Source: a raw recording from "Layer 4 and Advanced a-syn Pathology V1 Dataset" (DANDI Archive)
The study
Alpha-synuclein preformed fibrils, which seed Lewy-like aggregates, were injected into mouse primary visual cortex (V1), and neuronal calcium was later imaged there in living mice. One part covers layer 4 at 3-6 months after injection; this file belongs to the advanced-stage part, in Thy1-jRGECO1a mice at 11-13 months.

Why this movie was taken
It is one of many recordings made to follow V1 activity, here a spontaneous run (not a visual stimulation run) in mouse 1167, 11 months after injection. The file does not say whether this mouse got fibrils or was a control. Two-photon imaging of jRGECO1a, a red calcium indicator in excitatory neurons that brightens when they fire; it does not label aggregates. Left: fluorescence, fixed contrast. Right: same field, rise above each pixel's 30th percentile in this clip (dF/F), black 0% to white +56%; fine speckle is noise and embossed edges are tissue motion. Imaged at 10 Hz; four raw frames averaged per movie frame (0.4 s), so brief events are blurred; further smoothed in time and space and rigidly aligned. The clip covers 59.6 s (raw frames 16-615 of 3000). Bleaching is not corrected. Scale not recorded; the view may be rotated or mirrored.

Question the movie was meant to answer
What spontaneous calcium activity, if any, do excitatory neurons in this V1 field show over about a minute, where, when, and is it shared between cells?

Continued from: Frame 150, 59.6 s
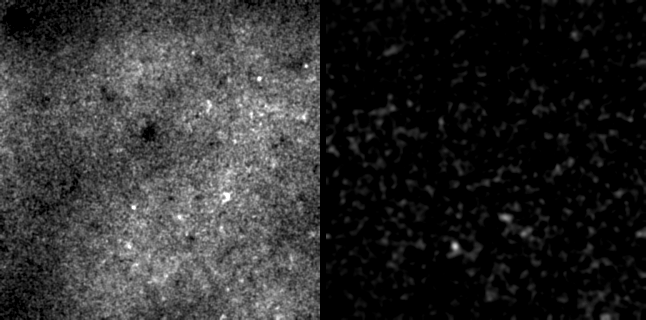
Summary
Excitatory neurons in this V1 patch fire sparsely while broad neuropil calcium, pooled from many dendrites and axons, rises and falls around them. Firing admits calcium and jRGECO1a brightens; pumps and buffers then clear it, and in Thy1-jRGECO1a mice the signal halves within 110-180 ms (PMC6181368), so sudden losses fit firing that stops. Calcium is highest at 0.0 s (about 25% above its low level) and falls by 1.2 s, possibly the tail of a shared burst. Broad rises peak near 4, 8.4, 13.2, 20.4, 25.2 and 39 s at about 5-10%, and one at 44-48 s reaches 20%. Lulls separate most of them; weaker or regional rises include the upper lateral one at 32.4 s. Within the broad rises, cells mostly peak 0.4 s to a few seconds apart, probably because common input recruits them at different latencies. Single cells or small groups also fire in quiet neuropil, as at 6.8, 36.0 and 59.6 s. The lull floor stays level from 1.6 to 59.6 s, so bleaching is slight. Vessels keep their outline and contrast and residual movement in the plane stays under half a pixel, so motion probably explains little.

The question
The movie answers partly. Spontaneous activity is present: brief events in scattered cells or processes across the field, and recurring broad neuropil rises. Sharing is loose, and more cells are active when neuropil is high. The tightest groups are four lower-field cells peaking together at 30.4 s without a wide rise, three distant sites at 21.6 s and a corner pair at 39.2-39.6 s; many cells join the 44-48 s rise in turn. Peak times coincide no more than time-shuffled traces would allow, so single coincidences may be chance. Some cells fire repeatedly: one lower soma is active at about 0.4, 4.0, 17.6, 26.4, 36.0 and 39.6 s. Fine synchrony cannot be judged, because 0.4 s averaging and smoothing blur timing and the opening event's onset is unseen. No link to alpha-synuclein can be drawn.

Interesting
1. Single cells sometimes precede broad neuropil rises, and the same ones recur: one upper cell at 7.6 and 43.2 s, one corner soma at 19.2 and, less clearly, 38.4 s. They may receive shared input early, or simply be active often. Confidence is low, with few examples. Test whether the same cells lead across all 3000 raw frames, against time-shuffled traces, then stimulate them holographically to see whether they influence the network.

2. Broad neuropil rises recur irregularly, often several seconds apart, which could reflect fluctuating arousal or long-range input. Similar fluctuations appear in another clip of this mouse and in mouse 1258. Confidence is moderate that they recur, low on cause, since behaviour was not recorded here and blood absorption is uncontrolled. Record pupil, running and a calcium-independent fluorophore simultaneously.

3. A ring-like central-lower structure stays bright in every frame, yet it rises with the broad events, to about 37% at 45.6 s against 24% around it, so it is probably an indicator-rich, responsive soma. Several pinpoint bright puncta instead rise only about 10% then, less than their surroundings. In other work jRGECO1a accumulates in lysosomes as bright puncta that respond weakly (PMC4846379, PMC6181368), and ageing neurons gather autofluorescent lipofuscin. Confidence is high on the responses, low on identity. Test by spectral or lifetime imaging, then matched histology with LAMP1 and phosphorylated alpha-synuclein staining.

